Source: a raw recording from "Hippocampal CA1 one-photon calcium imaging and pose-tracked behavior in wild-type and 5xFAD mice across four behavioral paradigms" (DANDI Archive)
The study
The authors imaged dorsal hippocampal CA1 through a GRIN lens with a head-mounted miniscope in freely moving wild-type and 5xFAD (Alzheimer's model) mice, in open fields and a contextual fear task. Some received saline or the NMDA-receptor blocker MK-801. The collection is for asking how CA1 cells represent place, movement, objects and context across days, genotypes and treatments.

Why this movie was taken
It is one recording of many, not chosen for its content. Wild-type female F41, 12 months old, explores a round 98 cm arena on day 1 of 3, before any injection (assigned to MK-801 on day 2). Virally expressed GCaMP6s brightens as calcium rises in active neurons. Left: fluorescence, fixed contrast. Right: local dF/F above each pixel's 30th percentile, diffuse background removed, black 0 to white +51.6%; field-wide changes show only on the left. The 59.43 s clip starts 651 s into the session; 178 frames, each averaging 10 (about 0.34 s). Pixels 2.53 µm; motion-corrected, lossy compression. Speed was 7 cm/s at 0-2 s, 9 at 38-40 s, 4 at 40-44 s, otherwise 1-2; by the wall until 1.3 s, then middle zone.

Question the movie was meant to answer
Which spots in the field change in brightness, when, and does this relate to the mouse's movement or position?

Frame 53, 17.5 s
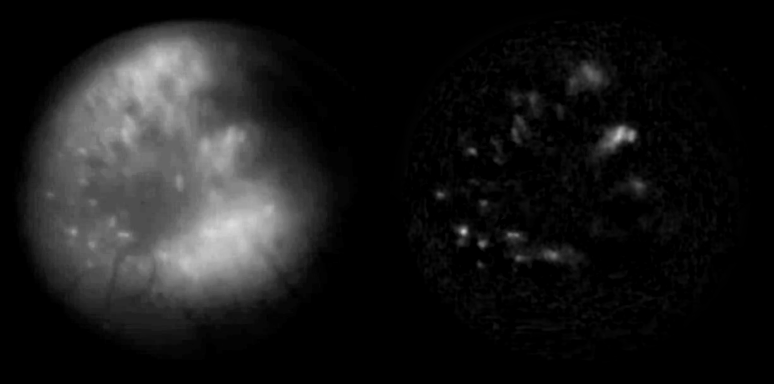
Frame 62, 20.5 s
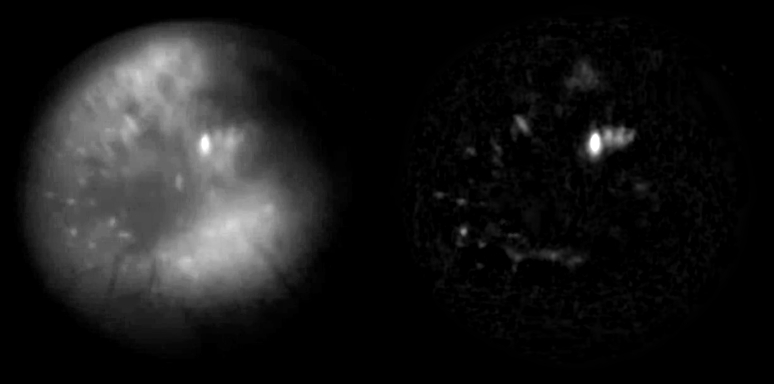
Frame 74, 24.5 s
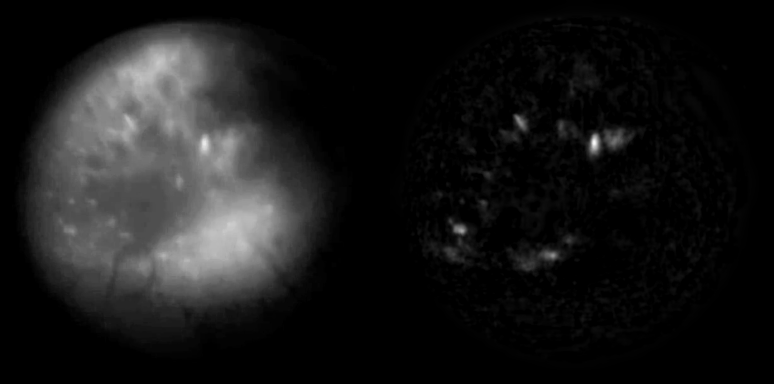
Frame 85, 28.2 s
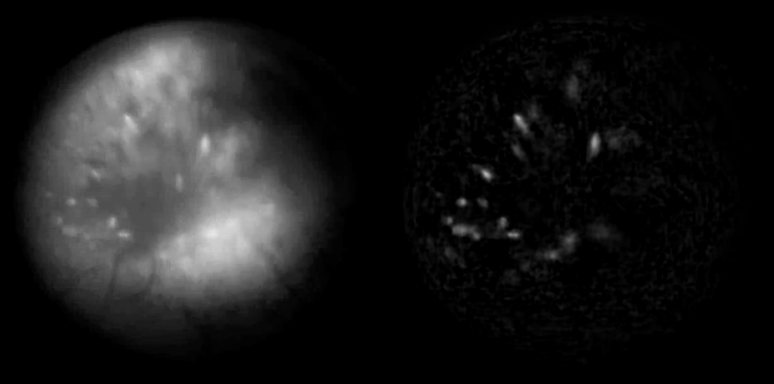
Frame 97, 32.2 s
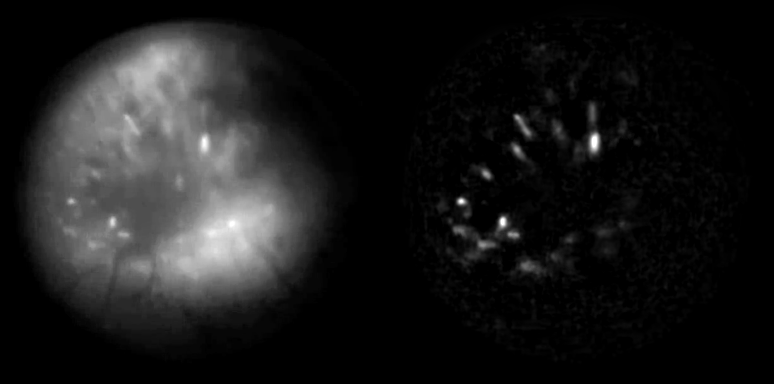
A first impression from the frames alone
The active ensemble seems to change from fast turnover with modest signals to a smaller set of strong, persistent cells after the run. Seen: before the run, bright areas at 17.5 and 35.3 s hardly overlap. After it, 45.3 and 59.4 s share about a quarter, and a few cells (oval, touching pair, curved group's partner) stay near the display ceiling for many seconds, while the strong cell, the elongated cell and most side-row cells fade. Inference: speed alone does not explain this, because at 1-2 cm/s the path is about 18-36 cm over 17.5-35.3 s and about 14-28 cm over 45.3-59.4 s. The run plus the slower phase adds roughly 34 cm of path, so the mouse may have entered a location whose cells fire strongly, lingered in one spot, or changed attention or arousal. Slow GCaMP6s decay of larger signals also increases overlap, and the intervals differ (18 versus 14 s).

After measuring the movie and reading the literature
Slow-fading cells, not a new persistent ensemble
After a short run, a few hippocampal cells in one mouse lit up strongly and stayed bright together, but cells also stayed lit for many seconds before the run, and this mouse's calcium signal takes seconds to fade, so no new mode of activity is shown.

What could not be tested comes first: no pose track or arousal measure is available, and this clip holds one run between long slow periods. What recruited the late cells is therefore unknown.

The mouse moved little, ran for two seconds, then slowed. The first reader saw CA1 change from fast turnover to a small, strong, persistent set. Their frames do differ as stated (overlap 0.03 vs 0.27), and map similarity is higher after the run at every matched lag. Drift, repeated frames and display saturation do not explain this.

The description mostly fails. The later set is not smaller: strong cells average 9.3 of 106 just before and 10.2 after, with equal participation ratio. Earlier signals were not modest. Long strong signals were not new: 8 of 16 began before the run. The ten brightest cells kept on average 0.66 of their signal over 14.1 s before and 0.57 after, although the first seconds of the clip kept only about 0.3. Nor is the run a change-point: the largest similarity increase comes from splitting the clip at 14 s.

Slow decay is a large part of the look of persistence. Its time constant is near 8 s, similar before and after, and above 3 s in all 106 strong ROIs, far slower than published cortical AAV-GCaMP6s. Cells stepping up at 40-48 s stay in the map to the end, and removing six of them abolishes the raw effect.

Evidence against a purely slow-decay account should be stated plainly. Shuffled events with decay added back give an average difference of 0.05, not the observed 0.19; p=0.084 means it is not excluded. Deconvolved similarity remains higher after the run (0.22 vs 0.10), at every decay constant tried, until ten cells are dropped. Decay alone accounts for about half of the late signal, and less before the run. One of five other clips, a 5xFAD mouse with fast decay, shows a distinct map during the pause after a run, which favours a place or state effect.

Averaging ten frames cannot create 8 s decays, but the excerpt's end and the choice of frames exaggerated the contrast. A new resting place is a reasonable, untested cause of recruitment; CA1 coding of location in immobility is published. I found no source paper, and the record does not mention this. In this one clip, the overlap difference is real, the regime-change reading is not supported, and nothing here is demonstrably new.

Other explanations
1. New place or behavioural state after the run recruits and keeps driving other cells. For: several strong cells first rise at 40-45 s; similarity across the run is lower (0.30 vs 0.42 at 8 s lag); the deconvolved excess; F12's distinct pause map; CA1 position coding in immobility is published. Against: no recruitment above chance, no change-point at 38 s. Untested: no pose, same zone throughout, one run. About 0.4 as cause of recruitment (compatible with the best explanation), 0.1-0.15 as a changed coding regime.
2. Arousal or attention change: no pupil, LFP or scored behaviour; untestable, about 0.1.
3. Projection, averaging, excerpting. Ten-frame averaging (0.34 s) cannot make 8 s decays. One-photon overlap of cells, background subtraction and the within-clip baseline can alter which spots count as bright, and the excerpt end cuts five of the 16 long runs; the chosen frames and unequal lags (18 vs 14 s) inflate the first reader's contrast. Using the left panel with a 10th-percentile baseline still shows the cells. Motion or bleaching about 0.03.
4. Aberrant travelling calcium waves after AAV. Tested with onset time against position in four epochs (18-35 ROIs each): 7 of 8 tests null; one, plane fit at 26-38 s, R2 0.26, p=0.010, uncorrected and before the run; none at 39.5-48 s (p=0.25, 0.50). About 0.05.
5. Path length: F34 bouts scored motionless carry listed speeds of mostly 0-1 cm/s, so summed 1-2 cm/s need not be displacement (inference; F41 has no listed motionless bout).

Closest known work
Nearest: PMC13400744 (opened, selected passages): CA1 place cells keep encoding location during awake immobility, driven mainly by a subset modulated by behavioural state. Same: a cell subset active at low speed. Differs: head-fixed electrophysiology with known position. Nothing in this movie is left as demonstrably new beyond it.
PMC11888600 (opened, selected passages): CA1 spiking during ripples encodes resting location; position known, spikes recorded.
PMC4177405 (opened, selected passages): AAV-GCaMP6s half-decay 0.51+/-0.46 s and 1.8+/-1.1 s in two cortical data sets; half-time here is 5.4 s.
PMC8775446 (opened, selected passages): same type of vector in CA1, event fitting with explicit decay.
PMC11265795 (opened, selected passages): titre-dependent aberrant hippocampal calcium waves after synapsin AAV; here CAG.

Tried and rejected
Drift, duplicate frames, left-panel saturation: rejected. Display ceiling: clipping or binarising leaves the raw difference. Run-locked recruitment: p=0.29. Smaller ensemble: rejected. Travelling wave at the run: not found. Change-point at 38 s: not found. First counts at >6% on 217 ROIs were uninformative (noise and vessel-edge ROIs exceed it); later counts use 106 ROIs with peaks above 15%. Independently shifted raw traces: p=0.080. Fixed-tau deconvolution left a short-lag excess (tau 10, 3 s lag: 0.40 vs 0.12) that vanished at 12 s lag (0.07 vs 0.12), with 1-4 bin pairs after the run. My first frame-matched figure (82% vs 54% kept) was one start frame; scanning all starts gives 0.66 vs 0.57 with a wide pre-run range. Side lead: decays are slower in four WT clips from three mice (median tau 3.6-7.8 s) than in two 5xFAD clips (1.5-1.6 s); behaviour, optics and expression uncontrolled.

